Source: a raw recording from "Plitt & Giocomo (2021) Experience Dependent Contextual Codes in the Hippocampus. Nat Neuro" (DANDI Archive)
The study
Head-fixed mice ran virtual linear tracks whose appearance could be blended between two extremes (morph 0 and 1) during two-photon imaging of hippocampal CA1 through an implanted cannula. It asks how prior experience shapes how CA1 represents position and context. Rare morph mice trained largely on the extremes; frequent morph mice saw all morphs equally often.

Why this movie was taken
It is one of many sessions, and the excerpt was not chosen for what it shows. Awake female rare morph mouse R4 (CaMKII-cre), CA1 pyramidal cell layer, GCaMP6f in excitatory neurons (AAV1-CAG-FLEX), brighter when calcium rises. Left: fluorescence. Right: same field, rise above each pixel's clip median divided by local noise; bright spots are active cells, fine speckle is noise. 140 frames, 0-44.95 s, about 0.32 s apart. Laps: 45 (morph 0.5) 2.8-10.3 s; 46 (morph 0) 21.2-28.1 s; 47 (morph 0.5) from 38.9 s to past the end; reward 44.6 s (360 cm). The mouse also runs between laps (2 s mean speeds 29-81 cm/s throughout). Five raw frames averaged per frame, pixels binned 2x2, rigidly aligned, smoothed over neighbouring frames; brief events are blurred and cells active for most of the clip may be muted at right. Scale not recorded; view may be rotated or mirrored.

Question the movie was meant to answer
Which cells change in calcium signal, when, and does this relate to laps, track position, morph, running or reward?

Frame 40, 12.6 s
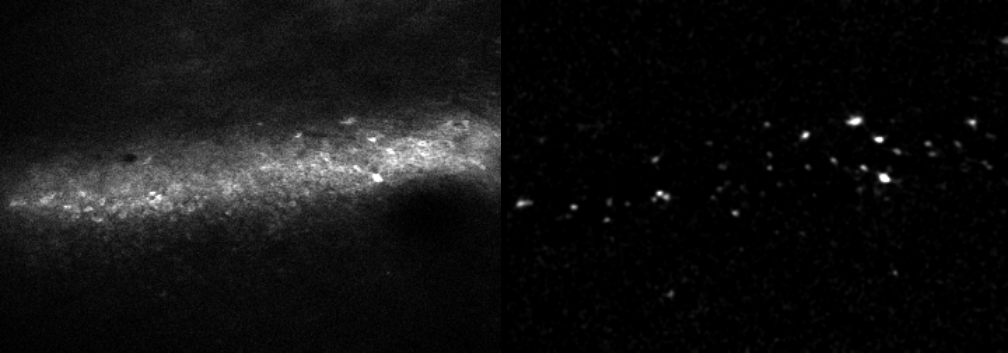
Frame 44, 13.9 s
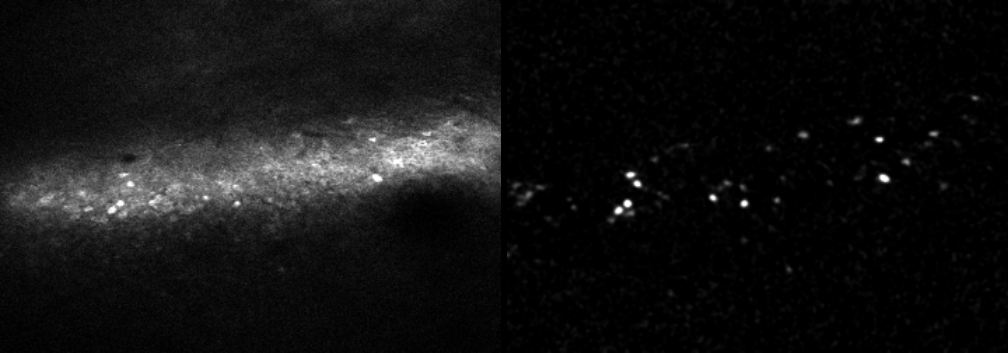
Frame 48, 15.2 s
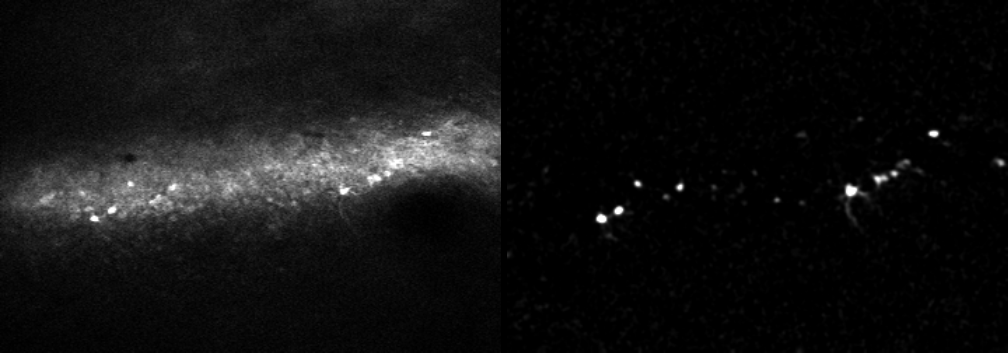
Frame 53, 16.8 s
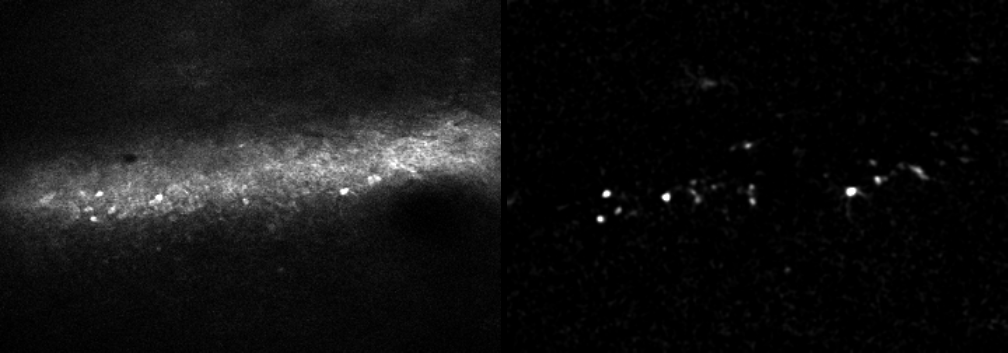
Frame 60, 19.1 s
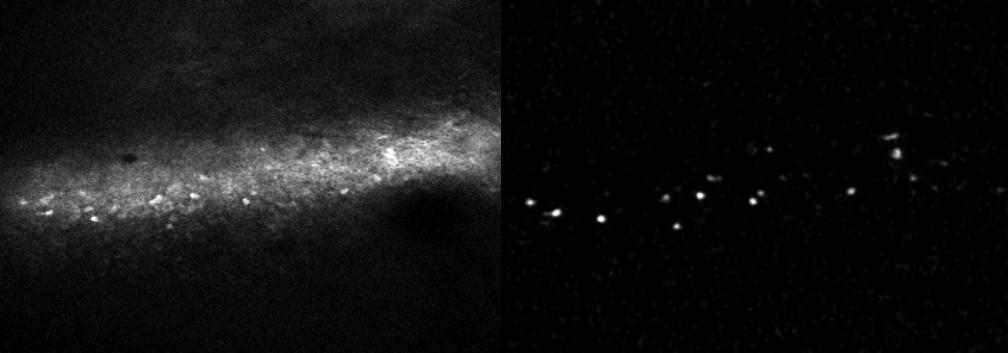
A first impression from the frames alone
A dendrite-like process loses calcium before its soma, over two successive bursts. Seen: process and soma brighten together at 14.9-15.2 s, the process is gone by about 16 s while the soma stays strong, it reappears at 16.8-17.1 s and fades again before the soma. Known: thin dendrites have more membrane per volume and can clear calcium faster, and back-propagating spikes can weaken during trains. Inference: either mechanism, or bursts that include dendritic spikes followed by somatic firing alone. Somatic saturation near the display limit and the smaller process signal are concerns.

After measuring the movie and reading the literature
Thin nerve-cell branch dims before its cell body
In a running mouse, a thin branch of one hippocampal neuron lit up with the cell body in two bursts but lost its calcium signal within about a second while the cell body stayed bright, which fits, but does not prove, faster calcium clearing in thin branches.

What cannot be tested comes first: without voltage, calibrated calcium or fast imaging, the cause stays inferred, and the source paper could not be opened.

What is seen is one CA1 cell, in two of two bursts, between laps 45 and 46 while the mouse ran. Its soma and a thin curved process brightened together at 14.9-15.2 s and again at 16.8-17.1 s; each time the process went dark within about a second of its peak while the soma remained lit. The process rose to 1442 units, fell to 16, rose to 1036 and fell to 29, against a control SD of 222. Clipping makes the soma look steadier than it is: in pixels that never clip it dips to 0.42 of peak, with the process then near zero.

At equal soma brightness, 60% of peak, the process was 1265 on the way up and 258 on the way down. No fixed display or indicator curve gives two values. A mask drawn from one burst gives the same result on the other.

Slower clearance in the soma explains this most simply. Summing the process signal with a decay of 1.05-1.2 s leaves 1-2% of the soma variance, and the two bursts fitted separately give 1.0 and 1.25 s; a plain delay leaves 48%. This gives little reason to invoke failing back-propagation or soma-only firing, without excluding them. That thin processes clear calcium faster is established knowledge; that it acts here, and that this process is a dendrite, are inferences.

Could processing have made it? Averaging five frames and smoothing over neighbours blur both compartments alike and share the same timing, so they cannot create the order, though they limit how fast a process decay can be measured. Alignment shifts were at most 0.8 px. Display clipping contributes but is not sufficient. The excerpt holds only this one episode of the cell, so repeatability across laps is unknown.

Elsewhere the evidence is mixed. Among 13 pairs in four movies from three mice, 9 had a dimmer process on the fall by more than 2 noise units, and 12 had that sign; one ran the other way. With masks drawn from later frames only 5 of 11 passed, and the pair from the same mouse's other session did not. The model's fit elsewhere ranges from 2 to 54% unexplained. I claim recurrence in some cells, not a rule.

Slower somatic kinetics are already stated for layer 5 neurons in awake mice (PMC6974354), and differing decay times are corrected for in GCaMP6f work (PMC6821494). What remains is an unplanned CA1 example: real, ordinary, and a reminder that soma fluorescence smears activity that a process may report more sharply.

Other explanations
1. Clipping, noise normalisation or a fixed indicator nonlinearity. For: clipping is real and exaggerates the soma plateau. Against: never-clipped pixels keep the order, and the process differs about fivefold at equal soma brightness. As sole cause 2%.
2. Back-propagating spikes weakening during the train. For: second process peak is 72% of the first. Against: separate fits to the two bursts give similar constants. Untested directly. About 7%.
3. Early dendritic spikes, then somatic firing alone. For: not excluded. Against: no extra soma input is needed by the fit. Untested directly. About 6%.
4. Motion, focus or overlapping cells. For: a soma signal in a dense layer may include neighbours. Against: largest shift 0.8 px, frame differences flat at 327-345, process returns in place, two halves of the soma differ only by 0.09 and -0.08 of peak. About 3%.
5. The process is an axon: not resolved; about 2% as a separate kinetic cause.

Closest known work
Nearest: PMC6974354 (opened, passages read), V1 layer 5, awake mouse, GCaMP6s. It states that rise and decay of calcium events were slower in the soma than in dendrites and cites buffering differences. Same: in vivo, soma slower. Differs: area, indicator, apical trunk and tuft. Left as new: only an unplanned example in CA1 with GCaMP6f, not a new phenomenon.
- PMC6821494 (opened, passages), motor cortex, GCaMP6f: corrects for different decay times of back-propagating transients in soma and dendrite. Same effect treated as expected; differs in area and resolution.
- PMC9795003 (opened, passages), cultured hippocampal pyramidal-like neurons, fura-2: dendritic signals appear faster and smaller. Differs: in vitro, onset rather than decay.
- PMC5504123 (opened, passages), layer 5 basal dendrites in slice: smaller diameter and higher surface-to-volume ratio offered for larger responses, not for decay.
- PMC10153397 (opened, passages), CA3 soma and dendrites in vivo, GCaMP6f: tuning; no decay statement in passages seen.

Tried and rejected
- "12 of 13 pairs" as a general claim: it counted sign only. Narrowed to 9 of 13 above 2 noise units, and 5 of 11 with masks drawn from later frames. Those later masks are often small or may catch other structures, so they are a harsh but imperfect test.
- "The pattern is general": withdrawn. Pairs were picked because a process was visible, and 3 movies with 11 pairs besides the main 2 are not a population sample.
- Soma core as sole evidence: rejected for clipping.
- Half-decay times as main test: rejected, since a second burst delays the soma crossing; the contrary cases are listed above.
- Main-movie pair at (94,218), 313 frame 67, 234 frame 73: left out because the "process" peaked before the soma or overlapped other structures. 525 frame 2: left out because its rise precedes the clip; its half-decay is 2.91 s soma, 0.69 s process.
- Panel offset first taken as 504 px; corrected to 507 before measuring.

